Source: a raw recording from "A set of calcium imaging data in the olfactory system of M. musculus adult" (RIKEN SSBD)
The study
In vivo two-photon GCaMP imaging of the adult mouse olfactory system, from sensory neurons to mitral/tufted cells, comparing activity during nasal airflow and during odors at several dilutions.

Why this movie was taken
It is one of many recordings, not chosen for what it shows. A living, tracheotomized mouse gets artificial sniffing, one cycle per 0.6 s (inferred), and a 12 s exposure to benzaldehyde 1:100 (inferred from the label). GCaMP3 reports calcium in olfactory bulb mitral/tufted cells, probably dendrites in glomeruli (inferred). Both panels show the same 493 x 24 µm strip. Top: fluorescence in gray. Bottom: dF/F against the mean of 48-53 s; black no change, red +30%, yellow +80%, white +150% or more, blue -25%, cyan -50%. The 265 frames, 0.105 s apart, each average 3 scans and cover 48.0-75.8 s of an 81 s recording. Odor onset, about 55 s, is inferred from other trials; no stimulus or sniff trace exists. There is no motion or bleaching correction, so tissue movement can also change the colours.

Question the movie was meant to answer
Does fluorescence in the strip change around the odor exposure or with the sniff cycle, and if so where, when and in which direction?

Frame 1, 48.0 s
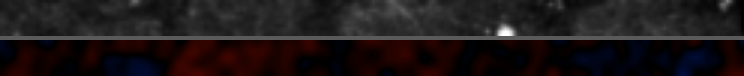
The olfactory bulb here is probably being sampled in its glomerular layer, where each mitral or tufted cell spreads a dendritic tuft to receive glutamate from the axons of sensory neurons sharing one odorant receptor. Excitation opens calcium channels and NMDA receptors in the tuft, so GCaMP3 brightens with input and firing; periglomerular and other inhibitory interneurons can hold it down. Patches of diffuse, finely textured neuropil separated by darker gaps fit several neighbouring tufts crossed by this narrow strip, though glomerular borders cannot be drawn with confidence. One compact, very bright body at the strip's edge may be a soma or an overfilled cell, and its brightness alone does not mean it is active.

Because the mouse breathes through a tracheal tube, nasal airflow is set by the artificial sniffs, which can themselves drive sensory neurons, in other work partly through mechanosensitivity. Benzaldehyde should then recruit only glomeruli whose receptors bind it.

The tissue is now in its pre-odor state. Broad, faint increases across the left-centre and middle of the strip, with faint decreases elsewhere, lie close to the baseline mean. They could be weak sniff-coupled or spontaneous activity, but noise or slight tissue movement would look the same in one frame.

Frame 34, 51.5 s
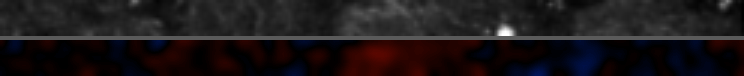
The bulb is already following the artificial sniffs before any odor. Calcium in the middle tuft rises and falls by only about 4-5% of its mean, but regularly: it peaks at 48.4, 49.1, 49.7, 50.3, 50.8 and 51.5 s, about one inferred sniff (0.6 s) apart. The left-centre neuropil pulses more weakly in step with it. The right tuft pulses more weakly still, about 2%, and roughly half a cycle away, so the present frame catches the middle tuft near a peak while the right is low. The left tuft wanders less regularly, by up to about 8%.

In other work, odorless airflow drives sensory axons on each sniff, at least partly through mechanosensation (PMC7378796), so each cycle here probably delivers a small volley of glutamate. Dendrites in one glomerulus share that input, which fits swings that follow the patch borders. Neighbouring tufts could differ in phase because their receptors respond to airflow at different latencies, or because inhibition delays some of them.

Tissue position shows no rhythm at this rate, and three repeat trials of this field show the same small pulsing, so movement and noise explain it poorly. Without a sniff trace, locking rests on the matching period. Any benzaldehyde response must exceed this background.

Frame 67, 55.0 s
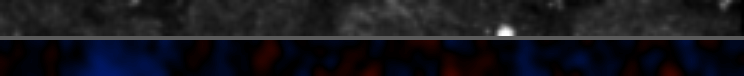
The tufts keep their small airflow rhythm up to the inferred odor onset, with no lasting change in calcium. The middle tuft peaks at 52.1, 52.6, 53.3, 53.9 and 54.5 s, each about 3-6% above its mean, then falls a similar amount below it between peaks; at 55.0 s it is on its way up again. Its resting drive is therefore steady: it neither gains nor loses activity over these cycles.

The right tuft's faint rises, as at 53.6, 54.2 and 54.7 s, fall between the middle tuft's peaks, so the two are still about half a cycle apart. The opposition repeats cycle after cycle, which fits separate sensory inputs timed by the same airflow better than unrelated spontaneous bursts. It cannot be bleaching, and sideways tissue movement shows no such rhythm.

The left tuft dips to about -10% near 53.1 s and about -7% now. Those dips lie within its irregular pre-odor scatter, so they are weak evidence for inhibition.

No benzaldehyde response is evident yet. Odor still has to reach the mucus on an inhalation, bind receptors and drive the synapse.

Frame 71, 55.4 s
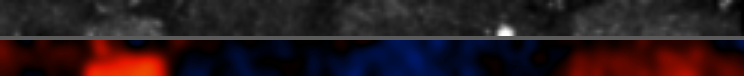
A strong, spatially selective excitation now begins, and its timing fits benzaldehyde first reaching the sensory neurons on one artificial sniff. The left tuft stays near or below baseline through 55.3 s, then averages above +30% by 55.4 s, with brightening also plain in the raw fluorescence. It leads. The right tuft has reached only about +10%, and its faint rise at 55.3 s is no larger than its usual airflow pulse, due at this moment. Far-left tissue rises by about 5%.

Such a steep start suggests near-synchronous glutamate release from many convergent axons, opening calcium entry across a shared tuft. The fairly sharp edges of the left response fit one glomerulus. Differences in latency probably reflect receptor affinity and local circuitry.

The middle patch rises faintly at 55.1-55.2 s, then dips about 5% below its mean. This is the next turn of its airflow rhythm, on time and at its usual size, so it is no evidence for interglomerular inhibition.

The bright body stays put, so movement explains the left jump poorly. In repeat trials the onset comes up to 0.3 s earlier but at the same point in the airflow rhythm, which supports odor arriving on an inhalation; without a stimulus trace, odor causation remains inferred.

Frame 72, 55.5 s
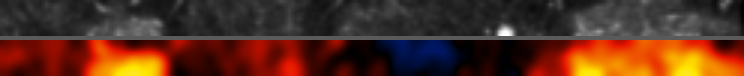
The excitation spreads to a second tuft region and grows in the first. Within one 0.1 s frame, the right patch climbs from about +10% to roughly +50%, with parts near +80%, while the left tuft averages about +65% and reaches +80% or more in its brightest part. Right neuropil brightens clearly in raw fluorescence too. Sensory axons to both regions are probably firing on the same inhalation, with the right input arriving about 0.1 s later. GCaMP3 reports calcium with a lag, so the underlying synaptic drive was probably faster still.

The right response is uneven, with two stronger zones, which could be two neighbouring glomeruli or differently driven dendrites within one.

Left-centre tissue moves from slightly below baseline to about +14%, and far-left tissue to a similar level, perhaps through their own weaker input or out-of-focus light from active tufts.

The middle patch, about 2% below its mean, is climbing out of an ordinary airflow trough. It therefore shows neither excitation nor added inhibition at this moment. The bright body stays near its baseline, making a global brightness change unlikely.

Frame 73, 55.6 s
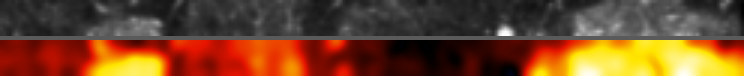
A third, weaker region joins the excitation while the right patch overtakes the left. The left-centre neuropil, only modestly above baseline at 55.5 s, now reaches about +30-50%. Its strongest part lies away from the left tuft, across a less active stretch, so light spilling from that tuft is a poor explanation. This tissue probably has its own sensory input, perhaps from receptors that bind benzaldehyde less well or axons recruited later in the inhalation.

The right patch climbs past +80% almost throughout, with spots approaching +150%, and its two stronger zones are merging. Its left edge, at about half that level, is also rising. The left tuft gains less, so its calcium rise may be slowing as entry comes closer to balance with extrusion.

The middle patch is about 6% above its mean, close to the size of its usual airflow peak, so odor excitation there cannot yet be told from the resting rhythm. Because this patch and the bright body's surroundings remain weak while others exceed +80%, the response stays selective even as it broadens.

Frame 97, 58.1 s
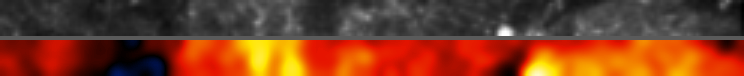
Odor excitation takes on the sniff rhythm in most of the strip, while the left tuft's excitation simply collapses. The right patch saturates the display in places (+150% or more) near 55.9 and 56.5 s, then peaks at about +118% at 57.2 s and +96% at 57.8 s. Its low level now, about +50%, is a trough between bursts as well as part of a decline. The left-centre neuropil bursts at 55.8, 56.4, 57.0, 57.5 and 58.1 s, and the middle patch at 56.3, 57.0, 57.6 and 58.2 s, rising to about +30%. Each inhalation probably renews glutamate release, and calcium partly clears in between. The regions peak at different times within each sniff.

The left tuft averages about +100% at 55.8-56.1 s, falls smoothly to about +30% by 57.3 s and is near baseline by 58.1 s. It shows no clear pulses on the way down, as if its input were being shut off rather than renewed. Sensory adaptation, presynaptic inhibition of the axons or periglomerular inhibition of the tuft could all do this. In other work, strongly adapting responses are already present in the glutamate reaching mitral/tufted dendrites (PMC8059884), which makes reduced input plausible.

The right patch's left edge declines more slowly and pulses little, so it may be a separate glomerulus. These divergent time courses argue against bleaching or a uniform shift.

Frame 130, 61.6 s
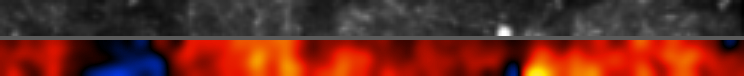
The right tuft region settles from a strong onset response to steady, sniff-by-sniff pulsing, while the left tuft stays switched off. Right bursts shrink from about +85% at 58.3 s to +77% at 59.0 s and +63% at 59.6 s, then hold at about +58-60%, with troughs near +27%. Sensory adaptation or growing inhibition could set this lower level, but the drive then holds, so neither keeps accumulating.

The left-centre neuropil pulses between the right bursts, its peaks falling from about +60% at 58.7 s to +40% at 61.7 s. The middle patch keeps bursting to about +33% on every cycle without weakening. Far-left tissue pulses too, a little lower each time. The right patch's left edge fades steadily with only a small ripple, strengthening the case for a separate tuft or dendrite cluster.

The left tuft shows almost no pulses and drifts from near baseline to about -10%. Loss of sensory input explains the missing bursts. The slow darkening is less certain as inhibition: a bright structure bordering this tuft dims by about 10% too, and the tuft stays close to baseline at this time in three repeats. Tissue drift in this recording probably contributes.

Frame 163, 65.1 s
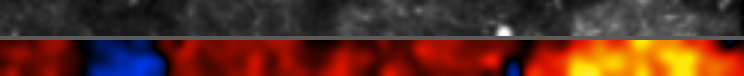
The circuit holds a steady rhythmic state, with each region excited once per sniff. The right tuft region peaks at about 62.0, 62.5, 63.2, 63.8, 64.3 and 65.0 s. Its bursts grow slightly, from about +58% to +68%, over troughs near +25-28%. Sensory axons are therefore probably still firing on each inhalation, and adaptation is not wearing this input down during these seconds.

The left-centre neuropil keeps its own bursts about half a cycle away, but its peaks vary between about +48% and +34% and its troughs sink to +17%. It is losing some drive, perhaps through adaptation or stronger inhibition. The middle patch's bursts shrink from about +31% to +25%, and far-left pulses ease slightly too. The present frame falls near a right-region peak and a left-centre trough, so the contrast between them now is one sniff phase and not a lasting switch.

The right patch's left edge continues its slow fade, again unlike the main part. The left tuft has no clear bursts and darkens to about -16%. The bright structure at its border dims alongside it, and in three repeats the tuft is still within about 4% of baseline at 65 s, so tissue drift may account for much of this depth.

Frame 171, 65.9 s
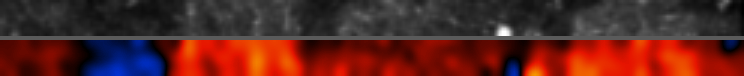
The tufts are driven by the sniff rhythm, each at its own phase. The right tuft region falls from about +68% at 65.0 s to +33% at 65.3 s, recovers to +70% by 65.6 s, then falls again by 65.9 s. The left-centre neuropil does nearly the reverse, peaking near 65.3 and 65.9 s. Over the cycles since 58 s, the order within a sniff is steady: the right first, far-left about 0.2 s later, left-centre about 0.33 s later and the middle about 0.42 s later. The same sequence appears in three repeat trials.

Each inhalation probably renews sensory input, and calcium clears between bursts. In other work, mitral/tufted cells respond to an inhalation with diverse latencies that sensory input alone does not explain (PMC6597857), so local circuits may add to differences in receptor timing. Before odor, the right already pulsed about half a cycle from the left-centre and middle. Odor therefore mostly enlarges an existing airflow order, with the right and left-centre peaking about 0.04 s earlier and the middle about 0.08 s later than before.

The tissue has shifted about 1.3 µm sideways since baseline but shows no movement at the sniff rate, so motion explains the pulses poorly. The left tuft still has no comparable rhythm.

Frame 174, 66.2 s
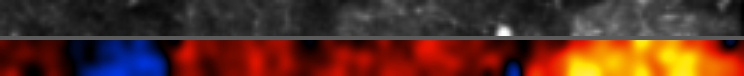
The right tuft region takes its next burst, another turn of the rhythm that has run since odor arrived. Its average calcium climbs from about +32% at 65.9 s to +65% by 66.1 s, with its strongest parts at +80% or more, then levels off; the raw neuropil brightens too. This peak comes about 0.5-0.6 s after the one near 65.6 s, close to the inferred sniff period. A fresh volley of glutamate from sensory axons probably drives the quick rise.

The left-centre neuropil meanwhile falls from about +34% to +16%, mostly after 66.0 s, probably as calcium clears between its own bursts. Far-left tissue also sinks, to about +4%. The middle patch peaks at 66.1 s, in step with neither, as expected if each glomerulus has its own place in the sniff. The right patch's left edge does not share the main part's burst, again suggesting a separate tuft. The left tuft shows no comparable rhythm.

A persistent decrease beside the bright body reflects its small displacement since baseline, and hardly changes through this cycle.

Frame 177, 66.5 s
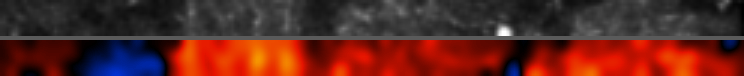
The left-centre neuropil receives its next burst of excitation as the right tuft region relaxes. Left-centre calcium climbs from about +16% at 66.2 s to +35-40% by 66.4-66.5 s, about 0.6 s after its peak near 65.9 s. The patch rises almost as a unit between steady borders, as expected for dendrites sharing sensory input.

The right region declines from about +65% to +29% by 66.5 s, probably as calcium is extruded and GCaMP3 releases it. The left-centre rise is already under way at 66.3 s while right calcium is still above +50%, so simple release from right-driven inhibition is less likely than separately timed sensory input, though indicator lag blurs the order.

Far-left tissue rises at 66.3 s and has faded by 66.5 s, keeping its place between the right and left-centre bursts; the middle patch, which follows them, is still rising. One inhalation thus seems to sweep through the glomeruli in a fixed order within about 0.4 s. The left tuft stays below baseline and takes no part.

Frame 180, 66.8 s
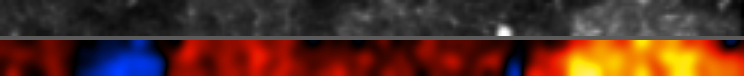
The right tuft region takes its next burst of excitation while the left-centre neuropil clears calcium. Right-region calcium climbs from about +29% at 66.5 s to +68% at 66.7 s, its strongest parts exceeding +80%, with raw neuropil brightening, and is still about +64% at 66.8 s. This peak again follows the last by about 0.6 s, and the rise takes only about 0.2 s, against a slower preceding fall. That asymmetry fits a brief volley of glutamate, then slower calcium extrusion and GCaMP3 unbinding. The bursts have not weakened since about 60 s and are even slightly larger, so adaptation is not progressively silencing this input.

Left-centre calcium falls steadily from about +40% to +19%. The middle patch falls with it, from about +22% to +12%, in the second half of its own sniff-locked pulse, which runs about 0.1 s behind the left-centre. Its pulses are smaller than earlier in the odor, so its drive is waning. The right patch's left edge hardly joins the burst, again suggesting a separate tuft. The left tuft stays below baseline through this cycle too.

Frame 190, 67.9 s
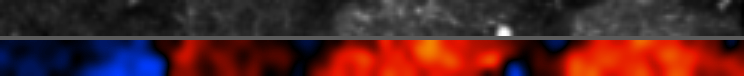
The circuit changes state here, with timing that fits the odor ending about 12 s after its inferred onset. The left-centre neuropil takes one more burst, averaging about +34% at 67.1-67.2 s, then falls to +13% by 67.6 s. Only a slight lift marks its next burst, due near 67.7 s, so sensory axons have probably stopped delivering an effective odor volley. Far-left tissue stops pulsing and drops from about +16% at 67.0 s to just below baseline. In three repeats it settles at or slightly above baseline, so here lost odor drive plus some dimming is likelier than inhibition.

The right tuft's last strong burst, about +76% at 67.4 s, is larger and broader than those before it, and then declines. Odor lingering in the mucus at high-affinity receptors could sustain it, or inhibition from other glomeruli may have eased.

The middle patch instead climbs almost as a unit from about +10% at 67.0 s to +32% by 67.9 s, its raw neuropil brightening. All three repeats show the same rise at this time, so it belongs to the trial's events and is not a chance burst. It builds smoothly over about a second, slower than a sniff burst. Release from interglomerular inhibition or a slow excitatory input could explain this off-like response; OFF responses are known in juxtaglomerular neurons (PMC3578271). The left tuft stays below baseline.

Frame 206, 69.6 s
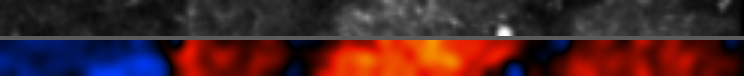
The odor-driven rhythm in the right tuft region is running down, while the middle patch settles into a sustained excited state. After 67.9 s the right region shows only a shoulder near 68.1-68.2 s, where a burst was due, then falls to about +20% at 68.4 s. It rebounds to +39% at 68.7 s, drops to +18% by 69.1 s and reaches +29% at 69.4 s. That spacing still fits the 0.6 s sniff, so sensory axons are probably firing on each inhalation, with shrinking volleys as residual benzaldehyde clears. In other work, small transients just after odor were attributed to incomplete clearance (PMC6597857).

The middle patch reaches about +39% by 68.2 s and holds there, with stronger spots above +50%. Its sniff rhythm, present before and during odor, has almost vanished. An airflow-driven input restored at offset should pulse with each sniff, so a tonic cause is likelier: prolonged release from inhibition, slow glutamate input or recurrent excitation within the tuft.

Left-centre calcium stays between about +3% and +12%, without the strong bursts it had in odor. Far-left tissue lies near -10%, although in three repeats it returns to baseline, so dimming of this recording probably contributes. The left tuft, near -20%, is likewise darker than in the repeats.

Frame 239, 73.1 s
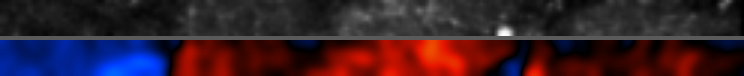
The middle tuft's off-like excitation is slowly running down, averaging about +39% at 69.7 s and +23% by 73.1 s. Its internal pattern of hot spots persists. GCaMP3 and calcium extrusion clear much faster than this, as the bursts showed, so the drive itself is probably waning: recurrent excitation fading, inhibition returning, or slow input weakening. It still shows little sniff rhythm. Three repeats decline more gradually, so dimming in this recording may steepen the fall.

The right tuft goes on pulsing at the sniff period. Weak peaks follow at 69.9, 70.6, 71.1, 71.6, 72.2 and 72.9 s, falling from about +25% to +16%, and its low values between them sink to about +5% at 72.5 s. The input is therefore shrunken but not silent, as expected if residual benzaldehyde is clearing towards an airflow-only drive.

The left-centre tissue stays modestly raised at about +14%, strongest along its border with the left tuft, with little rhythm, and dips to +8% near 73.0 s.

The left tuft darkens to about -25%, with far-left tissue following. Structures at its border and the bright body dim as well in this trial alone, so loss of focus or bleaching probably accounts for much of this; the repeats suggest a true decrease of no more than about 10%.

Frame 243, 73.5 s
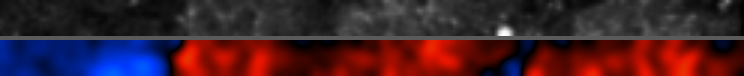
The right tuft region receives another of its sniff-spaced inputs, about 6 s after the inferred odor offset. Its calcium rises from about +5% at 73.2 s to +17-19% at 73.4-73.5 s across most of the patch, with slightly brighter raw neuropil. This peak follows the one near 72.9 s by about 0.6 s, so it continues a train and is not a new episode. A rise within 0.1-0.2 s suggests a synchronous volley from sensory axons, driven by airflow with or without residual benzaldehyde. Its swing is several times that of the pre-odor airflow pulse but far smaller than the odor bursts, so the input or the tuft's sensitivity remains raised.

The left-centre neuropil rises over the same moment, from about +10% at 73.1 s to +18%. Its rhythm has been weak since odor ended, so one joint rise does not establish a new sniff phase.

The middle patch's hot spots weaken slightly, from about +25% to +17% on average, continuing its decline. The left tuft stays near -25%, and steady borders argue against sudden sideways movement.

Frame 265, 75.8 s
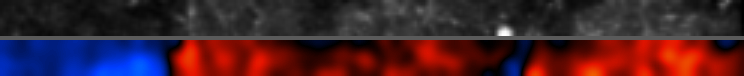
The circuit ends the recording still altered, more than 8 s after the inferred odor offset. The right tuft region is excited on every sniff: it peaks at 74.0 s (about +19%), 74.6 s (+25%) and 75.3 s (+28%) and is rising again at 75.8 s, with calcium falling to about +7-10% in between. These bursts are larger than the weak ones near 71 s, so the rhythm has partly regrown rather than simply decaying. Clearing odor alone would not predict that; recovery from adaptation or returning excitability, with airflow supplying each volley, is a plausible addition. The repeats also keep a right-tuft rhythm above its pre-odor size.

The left-centre neuropil dips to about +8% at 74.6 s as the right peaks, then reaches +22% at 75.0 s as the right falls. Its weak pulses thus return near their earlier half-cycle offset, though less regularly, and both regions are raised at 75.8 s.

The middle patch fades from about +24% at 74.4 s to +13%, so its off-like excitation is still ending. The left tuft remains near -25%. In repeats it lies only 5-9% below baseline at this time, and nearby structures have dimmed here, so lasting inhibition or lost airflow input may explain a small part and drift or bleaching much of the rest.

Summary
Mitral/tufted dendrites collect glutamate from receptor-specific sensory axons, while interneurons can limit their calcium entry. Before odor, the middle tuft already pulsed by about 4-5% every 0.6 s, the left-centre more weakly with it and the right weakly about half a cycle away, as expected for airflow-driven input. At 55.4-55.6 s the left tuft, then the right, then the left-centre neuropil became strongly excited, plausibly as benzaldehyde arrived on one inhalation. The right reached at least +150% by 55.9-56.5 s. The left tuft returned smoothly to baseline by 58.1 s and gave no further bursts.

From then until about 67.4 s the circuit held a rhythmic state. The right pulsed on every sniff, settling near +60% at its peaks, with far-left, left-centre and middle bursts following in a fixed order. Near the inferred odor offset, left-centre and far-left bursts failed, while the middle tuft rose to a plateau near +40% and lost its sniff rhythm. The right rhythm shrank until about 71 s but never stopped, and partly regrew by 75.8 s. The patches therefore differ in timing and duration, probably through both receptor input and local inhibition.

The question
Yes, on both counts, with timing inferred. Around the exposure, calcium rises in the left tuft from 55.4 s, the right by 55.5 s, the left-centre by 55.6 s and the middle within the next sniffs. The left falls back to baseline within 3 s, and most other odor bursts end near 67.4 s, when the middle rises. Three repeats show the same pattern.

Fluorescence also follows a 0.60 s cycle matching the inferred sniff. Its amplitude is about 4% in the middle and 2% in the right before odor, about 6% and 17% during odor, and below 1% in the middle but about 4% in the right afterwards. Right and left-centre peaks lie about half a cycle apart. Tissue position shows no such rhythm. Odor onset falls at the same point of the cycle in all four trials.

The late fall of the left tuft to -25% and of far-left tissue to -14% is not reproduced at that size: repeats give about -5 to -9% and slightly above baseline. Other structures dim in this trial too, so loss of focus or bleaching probably contributes. No stimulus trace, sniff trace or blank trial confirms the cause.

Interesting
First, the left tuft responds first yet switches off within 3 s, while the right keeps bursting for 12 s. I am confident of this, less so of any true suppression below baseline. Adaptation of its sensory input, presynaptic inhibition or periglomerular inhibition could explain it. Imaging axon terminals alongside tufts, a range of dilutions, and local GABA receptor block would separate these.

Second, glomeruli keep their own sniff phases. The right and left-centre were about half a cycle apart before odor and remained so, with the right and left-centre peaking about 0.04 s earlier and the middle about 0.08 s later in odor. The same directions appear in three repeats. Odor thus seems to enlarge and slightly shift an airflow-set order. Receptor latency or interglomerular inhibition could set it. Recording sniff pressure, changing sniff rate and silencing interneurons would test this.

Third, the middle tuft's rise after 67.0 s outlasts the inferred odor by several seconds and loses the sniff rhythm. That makes restored airflow input a poor explanation and favours release from inhibition, slow glutamate input or recurrent excitation. I am confident of the rise and the lost rhythm, and fairly confident that it is an off response. Varying odor duration, adding blank trials and stopping airflow at offset would test this.

